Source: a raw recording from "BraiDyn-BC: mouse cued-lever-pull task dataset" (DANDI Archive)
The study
Water-restricted, head-fixed mice learned over 15 sessions to pull a lever with the right forelimb within 1 s of a tone and hold it for a water drop, while the dorsal cortex was imaged. The same mice were also imaged at rest and, after training, under anaesthesia with sensory stimuli.

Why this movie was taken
It is one excerpt of many, not chosen for its content. Awake female VGluT1-Cre::Ai162 mouse, 94 days old, training day 3 (68 of 167 trials rewarded). GCaMP6s in excitatory neurons is imaged through the intact skull and reports population calcium, not single cells. Left panel: blue-excited fluorescence. Right panel: blue minus violet dF/F against each pixel's 25th percentile in the clip, -9.3% (black) to +23.8% (white), brighter = more active; some blood-flow signal remains on vessels. Olfactory bulbs at top, visual cortex at bottom, left hemisphere on the left. 199 frames, 0-59.4 s, about 0.3 s each (9 raw frames averaged); scale not recorded. Tones (0.2 s): 3.9, 28.2, 43.9 s (successful pulls) and 22.8 s (pull too short). Water: 4.3, 28.5, 44.6 s. Lever pulls, including many outside trials, licking and body movement were also logged.

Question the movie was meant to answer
How does activity across the dorsal cortex relate in place and time to tones, lever pulls, licking, reward and body movement early in training?

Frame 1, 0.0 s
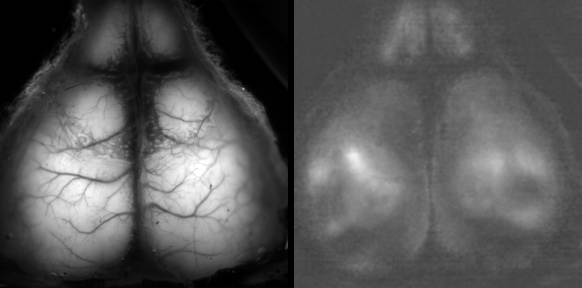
The dorsal cortex of an awake mouse is already active before the first tone (3.9 s), as a lever pull ends and the tongue is touching the spout. Its excitatory neurons carry GCaMP6s, so spiking lets in calcium and raises fluorescence. Each spot pools many cell bodies, dendrites and axons, with layer 2/3 the largest source in a comparable excitatory-neuron line (PMC7647397), and the sensor's slow decay means the signal can reflect activity from the preceding second.

In this network, thalamic input drives the sensory areas, motor areas drive movement through descending output, and long-range and callosal axons link areas and hemispheres. Right forelimb control and sensation lie mainly in the left hemisphere. On training day 3 the mouse is still linking tone, pull and water, so the experiment asks which areas follow the cue, and which follow the pull, licking, reward or general movement.

Now the somatosensory territories of both hemispheres are raised in patches, while medial frontal, midline and most posterior visual cortex stay lower. The strongest focus, nearly 20% above baseline, is in left anterolateral parietal cortex, probably near the forelimb area, with a weaker counterpart on the right. That side fits the right-limb pull logged at 0.0-0.2 s, and the lateral patches may carry orofacial signals from licking, although one frame cannot separate the two. The olfactory bulbs are moderately raised, perhaps with sniffing.

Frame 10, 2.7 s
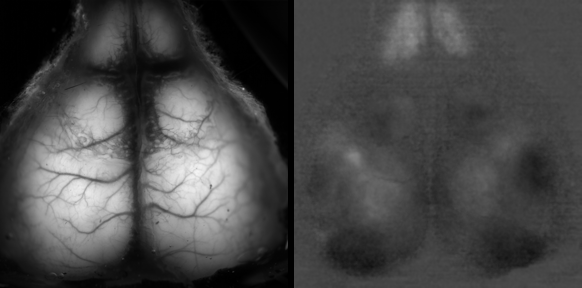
Before any tone, the bout of somatosensory and parietal activity first shifts and then winds down as the mouse stops moving. The left anterolateral focus weakens from the start, just after the lever pull ends, while activity builds behind and medial to it until about 1.8-2.1 s, probably in hindlimb-trunk and parietal association cortex. The right hemisphere follows more weakly. Callosal coupling or bilateral body sensation could explain this symmetry, and a shift from pulling-limb toward trunk or postural feedback is one possible reading, since licking continues to 1.1 s without the lever.

A lateral territory on each side, probably barrel cortex, rises far less than its surroundings, arguing against strong whisker drive. Left posterior visual cortex brightens briefly around 0.6-1.2 s.

Between 2.1 and 2.7 s most of the cortex dims, about a second after the last lick, and visual cortex on both sides falls below its baseline. Body movement on the load sensor is well below average over 2-4 s, so withdrawn movement and feedback are a likely cause, letting calcium clear. The olfactory bulbs brighten to about 2.1 s and are still raised at 2.7 s, so their input, perhaps from sniffing, outlasts both licking and the cortical bout.

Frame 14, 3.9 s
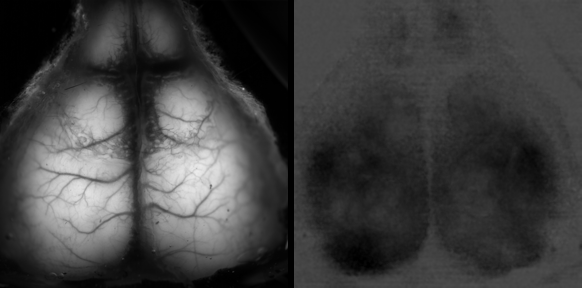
The cortex falls into a widespread trough just before the first tone, in a mouse that has neither licked nor pulled since 1.1 s, but its areas do not fall together. At 3.0 s activity briefly picks up, with the right anterolateral parietal focus now matching its left counterpart and visual cortex back near baseline. By 3.3 s a paired medial parietal territory, probably hindlimb-trunk or association cortex, stands out while frontal cortex dims. At 3.6 s frontal motor and lateral somatosensory areas plunge on both sides, yet traces of the parietal pair persist, and by 3.9 s frontal cortex has partly recovered as that pair sinks too.

Reduced excitatory firing during stillness could explain the bilateral low. The frontal plunge and rebound take only about 0.3 s each, near or beyond what GCaMP6s clearance allows (half-decay 0.36-0.65 s in one transgenic line, PMC4177405). However, the violet-excited signal hardly moves, so blood flow is an unlikely cause, and the cortex shifts too little to suggest displacement.

The olfactory bulbs fade by 3.3 s, before the frontal plunge, more than two seconds after licking stopped. No tone response is identifiable at 3.9 s; calcium has had little time to rise.

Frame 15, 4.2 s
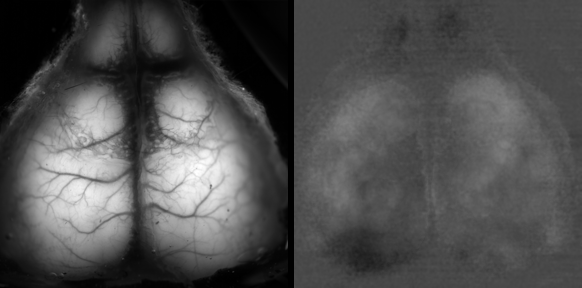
The cortex comes out of its trough within about 0.3 s of the tone, as the mouse starts licking (4.0 s) and makes its rewarded pull (4.2-5.1 s). Excitatory activity rises on both sides, by 5-12% of baseline fluorescence, most clearly in frontal motor cortex and the adjoining anterolateral somatosensory cortex, while lateral somatosensory areas recover from their deep low. Medial parietal cortex, the last area holding up before the tone, no longer stands out. Left posterior visual cortex and the olfactory bulbs stay low, so the rise is not uniform.

Motor drive and forelimb or orofacial feedback probably contribute, along with tone-evoked arousal. The near symmetry, with the right frontal side if anything stronger, argues against right-forelimb control alone; licking or bracing could recruit both hemispheres. Water at 4.3 s is probably too late to explain most of this rise. Tone, first lick and pull fall within 0.3 s of each other, too close to separate here. Vessel lines along the midline may reflect movement or blood flow, but over the cortex away from vessels the rise is largely calcium signal, because the violet-excited signal changes little.

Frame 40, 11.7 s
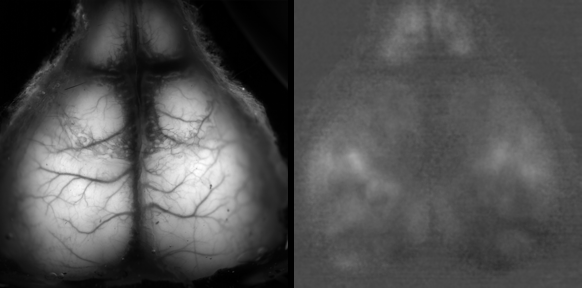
The cortex answers the rewarded pull with a strong, paired somatosensory-parietal response that outlasts it by seconds, while the mouse licks almost continuously from 4.0 to 9.7 s. By 5.4 s, about 1 s after water and just after the lever is released (5.1 s), excitatory activity is concentrated in medial parietal territories, probably hindlimb-trunk and adjoining forelimb cortex, while frontal cortex is only modestly raised. Postural and limb feedback during drinking is a likely drive, and the load sensor shows well above average body movement. Anterolateral frontal cortex is slightly low on both sides at 6.6 s despite the licking, so sustained licking does not keep this region raised.

Activity also outlines a quieter lateral patch, probably barrel cortex, especially on the left. After partly fading by about 8 s, anterolateral foci strengthen to about 9.3 s, spanning an untimed pull at 9.0-9.6 s; the most lateral foci build before it.

At 10.5 s, in the gap between the last lick and the next pull (10.7 s), nearly all cortex falls to or below baseline, with the left parietal pair least affected. The olfactory bulbs, bright from 5.4 s, remain raised then, so they outlast the licking. By 11.7 s, during renewed pulling, cortex has recovered, with weaker lateral somatosensory foci, while the bulbs fade.

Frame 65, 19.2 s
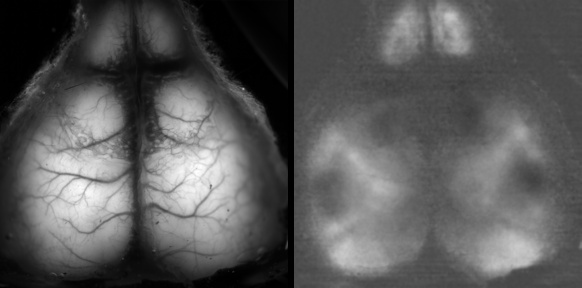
Without a tone or water, the cortex swings between two opposed patterns as the mouse pulls, pauses and pulls again, so trial events are not needed for changes this large. Paired limb somatosensory-parietal activity at 12.9 s belongs to an untimed pull bout (10.7-13.4 s) and weakens by 14.1 s, as frontal cortex dims. At 15.6 s, with no pull or lick for 2 s and body movement at a tenth of its session average, the pattern inverts: medial frontal cortex rises by 6-10%, midline, probably retrosplenial, cortex by about 5%, while limb-parietal territories sink on both sides, deeper on the right. Withdrawn limb feedback explains the sinking; the medial rise could be a resting or a preparatory state.

Pulling and licking resume at 16.3-16.4 s and activity rises broadly by 16.8 s, including retrosplenial cortex, though bright midline vessels show residual blood-flow signal inflating it there. By 18.0 s paired forelimb-region foci stand out, stronger on the left, fitting right-limb pulling. At 19.2 s, just after the pull bout ends (18.8 s), activity has spread into medial parietal and both visual cortices, perhaps through arousal, around quiet probable barrel patches.

The olfactory bulbs drop with limb cortex at 15.6 s and return by 17.7 s, over a second after licking resumes, so a shared behavioural state may sometimes link them.

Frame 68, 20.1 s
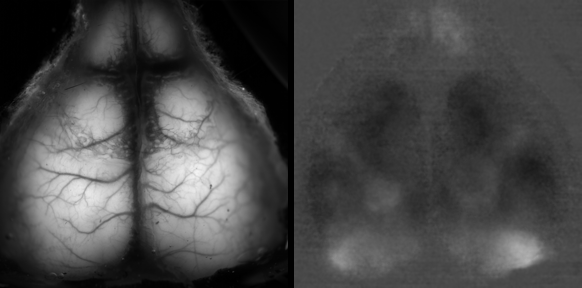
The bout of limb activity shuts down within about 0.9 s while visual cortex stays active, so the two systems are being driven at least partly separately. The mouse has just let go of the lever: the last lick is at 18.1 s and the pull bout ends at 18.8 s, so motor drive and sensory feedback are being withdrawn. Frontal motor and medial parietal cortex dim first, by 19.5 s. Paired anterolateral foci, probably forelimb or orofacial, last until 19.8 s and have nearly gone by 20.1 s. Frontal and probable barrel cortex then lie below baseline on both sides. Small opposite changes in the violet-excited signal deepen this trough slightly, but most of it is a fall in calcium signal.

Visual cortex peaks around 18.9-19.2 s and fades more slowly, strongest laterally on the right. Vision, eye movement or lingering arousal could sustain it, whereas at 2.7 s it sank with the rest. A small left medial parietal patch, perhaps association cortex, also persists, with a weaker right partner.

Midline retrosplenial cortex has not risen so far, 1.3 s after the pull ended. The olfactory bulbs fade alongside limb cortex, left faster than right, adding support for a shared state.

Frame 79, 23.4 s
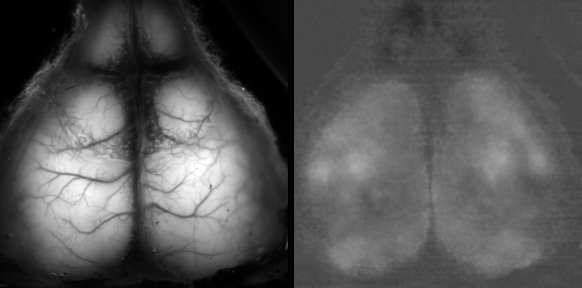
The limb somatosensory cortex falls into a deep, paired low while the mouse is still, then rebounds after the tone at 22.8 s. By 21.3 s its medial parietal core, probably hindlimb-trunk and adjoining forelimb cortex, is 8-9% below baseline on both sides, while medial frontal, probably secondary motor, cortex rises, especially on the left, reaching 7-10% at 21.9 s. The midline-versus-limb opposition thus appears a little over 2 s after the last pull, with no lick or pull logged and almost no body movement over 20-22 s. Retrosplenial cortex rises only slightly.

Lateral areas, probably barrel cortex, recover and brighten to about 6% by 21.9-22.2 s before fading, while visual cortex fluctuates and dims after 21.9 s, so the low is confined to limb territory. Whisker input is possible, but the olfactory bulbs stay low, giving no support for vigorous sniffing.

Licking begins at 22.9 s and the pull at 23.1 s. Activity is broad by 23.1 s, within 0.3 s of the tone, and by 23.4 s shows paired forelimb-region and more lateral, perhaps orofacial, foci. This resembles the first tone's rebound although this pull was too short, so reward is not required; tone, movement and arousal remain inseparable.

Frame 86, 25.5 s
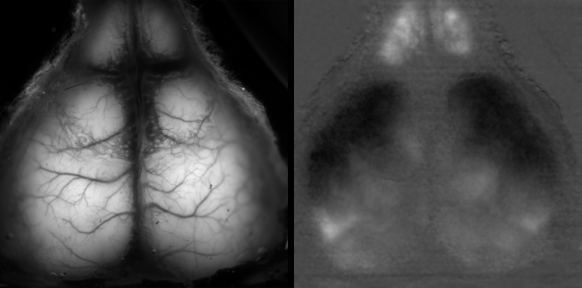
During and after the failed pull (23.1-24.4 s), the cortex passes activity from limb to posterior territories, then its anterior and lateral areas drop into a deep, paired low. Forelimb-region foci sharpen until 24.0-24.3 s as frontal cortex eases, consistent with limb feedback while the lever is still being pulled. By 24.6 s activity includes medial parietal and visual cortex and paired posterolateral wedges bordering a quiet right probable barrel patch. These wedges, perhaps posterior barrel or adjoining higher visual cortex, peak around 24.9 s, the left near 20%; whisking or visual input could drive them, while a direct tone response seems late.

The olfactory bulbs, still low at 24.0 s when licking stops, brighten by 24.6 s and peak at 25.2 s, perhaps as the mouse sniffs. Frontal motor and lateral somatosensory cortex then plunge by 25.5 s, about a second after the lever is released, sparing midline and posterior areas. Withdrawn motor drive is plausible. The frontal fall is carried by the calcium-sensitive channel with little violet change, so blood flow is not its main cause, although the brain shifts very slightly here. Bright bulbs over low anterolateral frontal cortex also followed the rewarded pull at 6.6 s, so this pairing does not require water.

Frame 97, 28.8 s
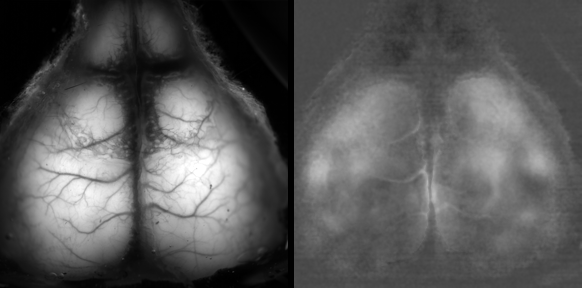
The cortex sinks into another widespread low before the third tone, then rebounds as the mouse makes a rewarded pull. The frontal and lateral trough has lifted by 26.4-26.7 s, around a brief lick contact (26.2-26.4 s), leaving right limb-parietal cortex as the clearest focus through 27.0 s, with little on the left. Callosal coupling therefore does not enforce symmetry. No pull is logged, so left-limb or uneven postural feedback is plausible, whereas right-forelimb use should favour the left hemisphere.

By 27.6 s this focus has nearly gone and both hemispheres are low, the left more deeply. Frontal cortex recovers first, from 27.9 s and around the tone at 28.2 s, while limb-parietal cortex stays low, perhaps reflecting movement preparation or early tone-evoked arousal. Licking starts at 28.3 s and the pull at 28.4 s. By 28.8 s, frontal, forelimb-region and lateral, probably orofacial, cortex are active on both sides, fitting pull and licking, though bright midline vessels show that blood-flow or movement signal inflates the rise along them.

The olfactory bulbs fade by 27.0 s and remain low, so the rebound does not require their recruitment.

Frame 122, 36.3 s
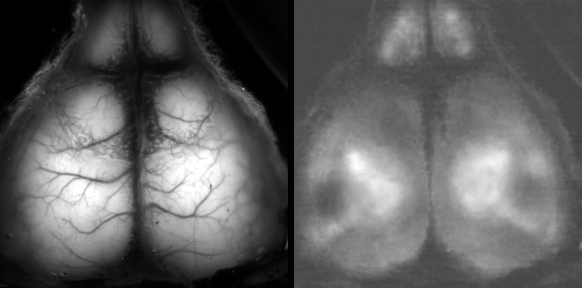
The limb somatosensory-parietal cortex takes over from the frontal and lateral areas within about 1.5 s of water and stays active on both sides through 36.3 s, as the mouse keeps drinking and pulling. The same shift followed the first reward. Licking lasts from 28.3 to 32.4 s and the pull bout to 29.9 s. The forelimb region weakens at 30.6-31.2 s, then strengthens to about 23% at 33.9 s, with an untimed pull and licks at 33.4-33.6 s. It dips once more at 34.5 s and rises during a longer pull bout (34.8-36.4 s), when the hindlimb-trunk region reaches its own peak of about 20%. Repeated movement, not slow GCaMP6s decay, therefore sustains this response. The right side leads at 35.1 s, but near-symmetry has returned by 36.3 s, again fitting whole-body feedback better than right-forelimb use alone.

Frontal cortex is low until 32.4 s and then modestly raised. Probable barrel patches remain comparatively quiet, with active wedges behind them, while visual cortex joins by 36.3 s, perhaps with arousal.

The olfactory bulbs are bright at 30.0-31.5 s, nearly back to baseline at 33.9 s, bright at 34.5 s between pulls, and bright again at 36.3 s, strengthening the case for partly separate drive, perhaps sniffing.

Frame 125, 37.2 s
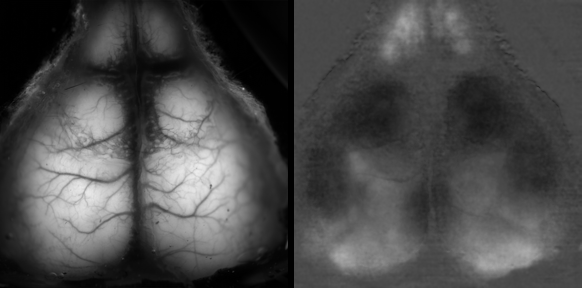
The long limb-parietal bout collapses within about 0.6 s while visual cortex stays active, much as at 20.1 s. The mouse has just stopped: the last lick is at 36.0 s and the lever is released at 36.4 s. At 36.6 s the paired territories are only slightly weaker. By 36.9 s they have dimmed sharply on both sides, and by 37.2 s only faint remnants persist, probably calcium still clearing. Frontal motor and lateral somatosensory cortex, including probable barrel areas, then fall below baseline. Limb feedback and motor drive ending together is the likely cause. The fall is close to what GCaMP6s clearance allows (half-decay 0.36-0.65 s in one transgenic line, PMC4177405) and the violet-excited signal barely changes there, so blood flow need not be invoked; the skull margin's shifted outline at 37.2 s shows only very slight motion.

Posterior visual cortex instead stays raised on both sides, so vision, eye movement or arousal may be driving it separately. Midline, probably retrosplenial, cortex has sunk with the motor areas so far.

The olfactory bulbs remain bright, the right fading more. This repeats the bright-bulb, low-frontal pairing of 6.6 and 25.5 s, now about 8.7 s after water, so water is not needed; the end of a movement bout may matter more.

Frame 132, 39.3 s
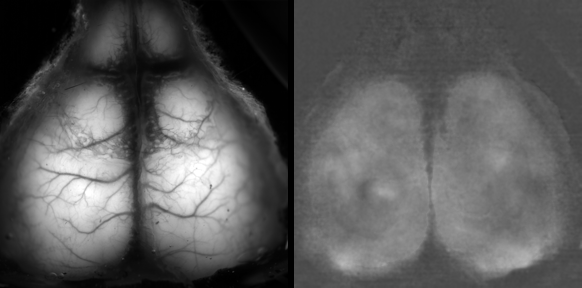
The limb shutdown runs on into a moving wave of low activity that ends in a broad rebound as the mouse starts licking again, without any tone. Frontal motor and lateral somatosensory cortex reach their deepest low at 37.5 s. Medial frontal cortex then recovers first. By 38.4 s it is raised by about 5%, with midline, probably retrosplenial, cortex only slightly up, while paired limb-parietal territories sink and probable barrel patches are partly spared. The midline-versus-limb opposition thus appears about 2 s after the lever was released, as it did at 21.3 s. Nothing is licked or pulled from 36.4 to 39.0 s, so withdrawn movement and sensory feedback are the likely cause.

At 38.7 s the low deepens again across somatosensory cortex, then largely lifts within 0.3 s as licking begins at 39.0 s. By 39.3 s activity is nearly uniform, with small left medial parietal and right forelimb-region foci. Movement onset or arousal could drive this. The violet-excited signal changes little in most areas, so blood flow explains at most a small part. Earlier rebounds near tones may therefore also belong partly to movement onset.

Visual cortex stays raised throughout, whereas the olfactory bulbs are low by 38.4 s and do not join the rebound.

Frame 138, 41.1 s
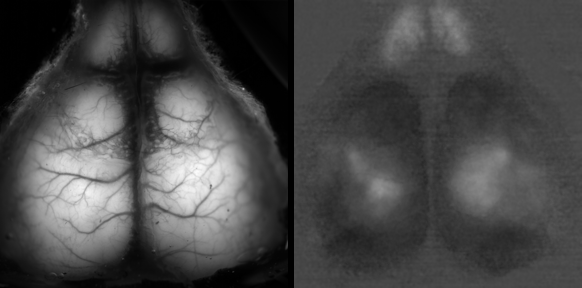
The uniform rebound gives way to a paired limb somatosensory-parietal bout with no tone or water, spanning licking at 39.0-40.5 s and an untimed pull at 39.7-40.4 s. It starts differently on each side. The left brightens from the small medial parietal focus, probably hindlimb-trunk cortex, already present at 39.3 s before the lever moves, and then extends toward the forelimb region. The right begins near the forelimb region and fills in medially by 40.2 s. Separate limb or postural feedback reaching each hemisphere could explain this, with callosal coupling perhaps helping them converge.

As these territories peak around 40.2-40.8 s, frontal cortex dims first and visual cortex fades, so the bout is not general arousal of all cortex. By 41.1 s, after lever and spout are left alone, nearly everything else is below baseline, visual cortex included, while the limb pair weakens but persists. This matches 10.5 s and reverses 37.2 s, so limb and visual activity can outlast each other. The final drop is shared across cortex but slow enough for GCaMP6s clearance, with little violet-excited change, so reduced firing suffices.

The olfactory bulbs rise from 39.9 s, about a second after licking starts, and stay bright, perhaps with sniffing during movement.

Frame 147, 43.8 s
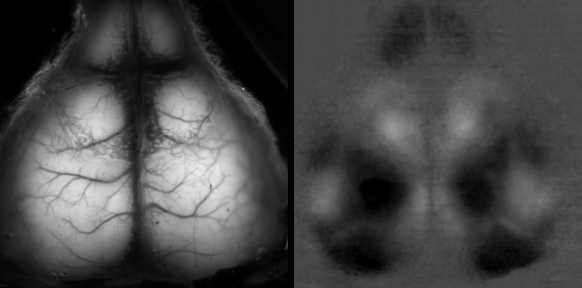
The cortex swings into its clearest midline-versus-limb state so far, around the time of the third rewarded tone (43.9 s), after more than 3 s with no lick or pull. The limb pair winds down first, the left mostly gone by 42.0 s while the right lingers to 42.6 s, so feedback is probably withdrawn unevenly. Visual cortex sinks and small lateral foci, probably barrel cortex, appear by 42.9 s. At 43.2 s most cortex is low, with the left limb core already deepening.

By 43.8 s paired medial frontal, probably secondary motor, foci are raised by about 8% beside lateral barrel patches, while limb and visual cortex lie far below baseline. Midline retrosplenial cortex is only weakly raised. The medial frontal rise is already under way at 43.5 s, before the tone, so the tone did not start it. Stillness, perhaps with whisking or motor preparation, fits: body movement is low over 42-44 s, and similar states at 15.6 and 38.4 s also came within a second of the next lick or pull.

Visual cortex was raised at 38.4 s, so it is not fixed to either side of this opposition. The olfactory bulbs fall with limb cortex, supporting a shared state, as at 15.6 s.

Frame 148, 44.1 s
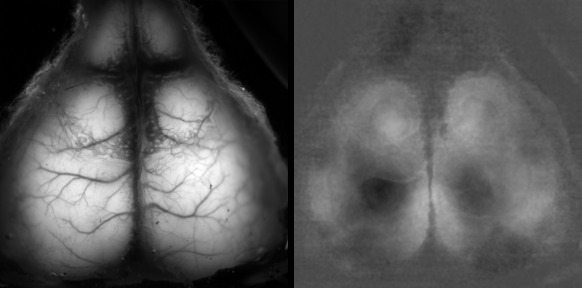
The cortex responds within about 0.3 s of the third tone by broadening its midline state instead of replacing it. Excitatory activity spreads from the medial frontal foci across most of frontal motor cortex on both sides. The sharpest gain along the midline is in paired retrosplenial cortex, from about 2% to 10%. Limb-parietal cortex recovers only partly, the left still lower than the right, and visual cortex returns near baseline.

Licking starts at 44.0 s, but the pull is not logged until 44.5 s and water comes at 44.6 s, so neither pull feedback nor reward can drive this rise. Tone-evoked arousal, licking, preparation of the pull and continuation of the state already present at 43.8 s all remain possible. A tone contribution is credible: in the same mouse on training day 1, retrosplenial cortex rose by about 8% on average within 0.6 s of eleven tones that drew no rewarded or timely pull. Small sound-triggered movements could still carry it, as shown for mouse visual cortex (PMC9905016). The persistent limb low suggests that strong limb feedback has not yet arrived, as at 28.2 s.

The midline sinus stays darker than the cortex beside it, favouring a tissue signal, although a bright left parietal vessel shows residual blood-flow or movement signal. The olfactory bulbs recover toward baseline without becoming active.

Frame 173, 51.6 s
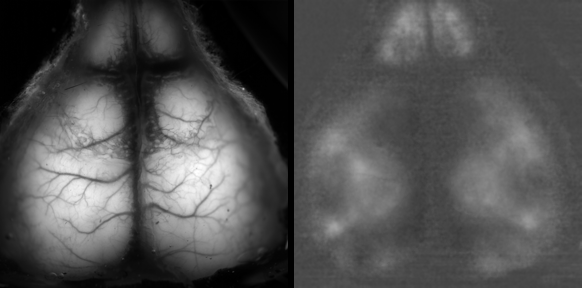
The cortex leaves its midline state for the same limb somatosensory-parietal response that followed both earlier rewards. The right forelimb focus starts first, by 44.4 s, after licking begins (44.0 s) but before the logged pull (44.5-45.9 s), and stays the larger until the left matches it at about 23% by 45.6 s. As the lever is pulled with the right limb, early left-limb bracing or reaching is a plausible extra source. By 45.3 s lateral, probably orofacial, foci are strongly active and medial frontal cortex is fading, retrosplenial cortex more slowly. Bright midline vessels show that blood flow or movement inflates the signal along them, but the focal parietal activity persists after they fade.

By 46.5 s excitatory activity extends through probable hindlimb-trunk cortex and posterolateral wedges, encircling quieter probable barrel patches. It weakens by about 47.4 s, strengthens again to 50.4 s and fades by 51.6 s. Licking to 49.3 s with high body movement, then an untimed pull bout from 49.9 to 51.8 s, renews the input beyond GCaMP6s decay.

The olfactory bulbs are near baseline at 45.3 s but bright from 45.9 s onward. Their rise again comes nearly 2 s after licking begins, perhaps through sniffing, and here it coexists with limb activity.

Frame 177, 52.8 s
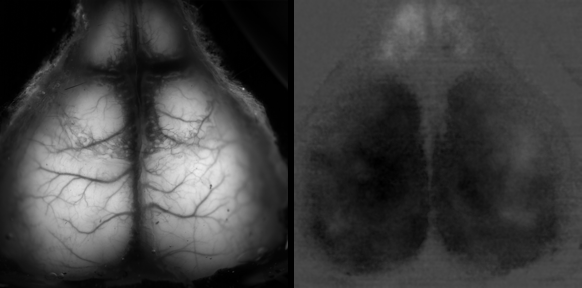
The limb bout ends unevenly, medial cortex before lateral and left before right, and the whole dorsal cortex then drops into one of its deepest lows. The untimed pull bout stops at 51.8 s and the last licks are at 52.0-52.2 s. Left medial parietal activity weakens from 51.9 s, while activity on the right spreads laterally into the previously quiet probable barrel patch. By 52.5 s this right lateral territory is the main active region, and medial limb cortex is at or below baseline on both sides. Left whisker, facial or forelimb input could sustain it after trunk and hindlimb feedback ends. Bright midline vessel edges at 51.9 s suggest a brief movement or blood-flow change.

By 52.8 s only faint right lateral remnants remain, and left limb-parietal cortex is lowest. Visual cortex sinks too, unlike at 37.2 s, so this is a more global shutdown. Reduced firing as movement stops is likely; a small rise in the violet-excited signal deepens the last drop only slightly.

The olfactory bulbs stay raised, the right fading more, again outlasting licking and pulling.

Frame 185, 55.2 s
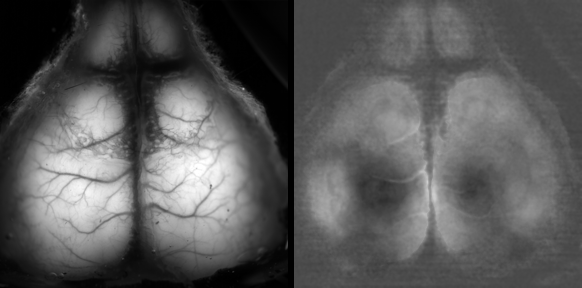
The cortex repeats its midline-versus-limb sequence about 10 s after the last tone and water, so neither is needed to start it. It unfolds in a pause with no lick or pull from 52.2 to 55.0 s. Most cortex bottoms out at 53.1 s on both sides. Medial frontal, probably secondary motor, cortex then recovers and is raised by 54.0 s, while limb-parietal cortex stays deeply low. Probable barrel patches follow, the left before the right, and by 54.6-54.9 s retrosplenial cortex is active too as posterolateral visual cortex sinks. Withdrawn limb feedback during stillness, perhaps with whisking, remains plausible, and the late medial rise could be preparatory.

Licking resumes at 55.0 s and an untimed pull begins at 55.1 s. By 55.2 s activity spreads across frontal and lateral cortex and retrosplenial cortex strengthens to about 10%, with limb cores still lowest. This closely resembles 44.1 s, so movement onset can produce that broadening without a tone, although the tone may have added to it then. Bright vessels indicate some blood-flow or movement inflation near the midline.

The olfactory bulbs fall below baseline by 54.0 s and rebound modestly with the broad rise, fitting a shared state change.

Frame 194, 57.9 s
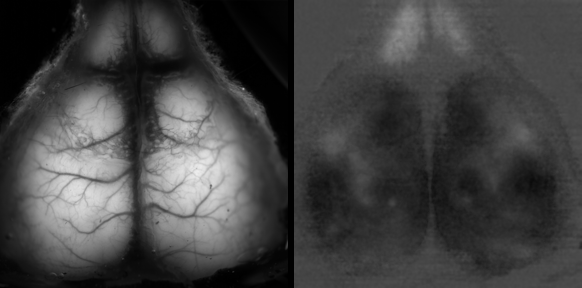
The cortex runs from its midline state into a limb somatosensory-parietal bout and out again within about 2.5 s, with an untimed pull (55.1-56.8 s) and licking (to 56.7 s) but no tone or water. By 55.8 s the low limb cores have filled in and frontal cortex is still broadly raised. Forelimb-region activity then sharpens, compact on the left and broader on the right, and extends into probable hindlimb-trunk cortex by 57.0 s as frontal and retrosplenial cortex fade. Posterolateral wedges and left posterior visual cortex join, around quieter probable barrel patches. Pulling and licking with limb and postural feedback probably drive this order, as after the tones. Post-reward bouts ran longer, in step with longer licking and repeated pulls, so drinking may prolong this response rather than start it.

By 57.6 s, less than a second after the lever is released, activity shrinks to paired anterolateral strips, and by 57.9 s frontal and barrel cortex are low, with faint forelimb or orofacial remnants and a small left medial parietal spot. Withdrawn drive is likely, with blood-flow residue deepening the low only slightly.

The olfactory bulbs dip at 55.8 s, brighten with the limb bout and outlast it, again suggesting partly separate drive.

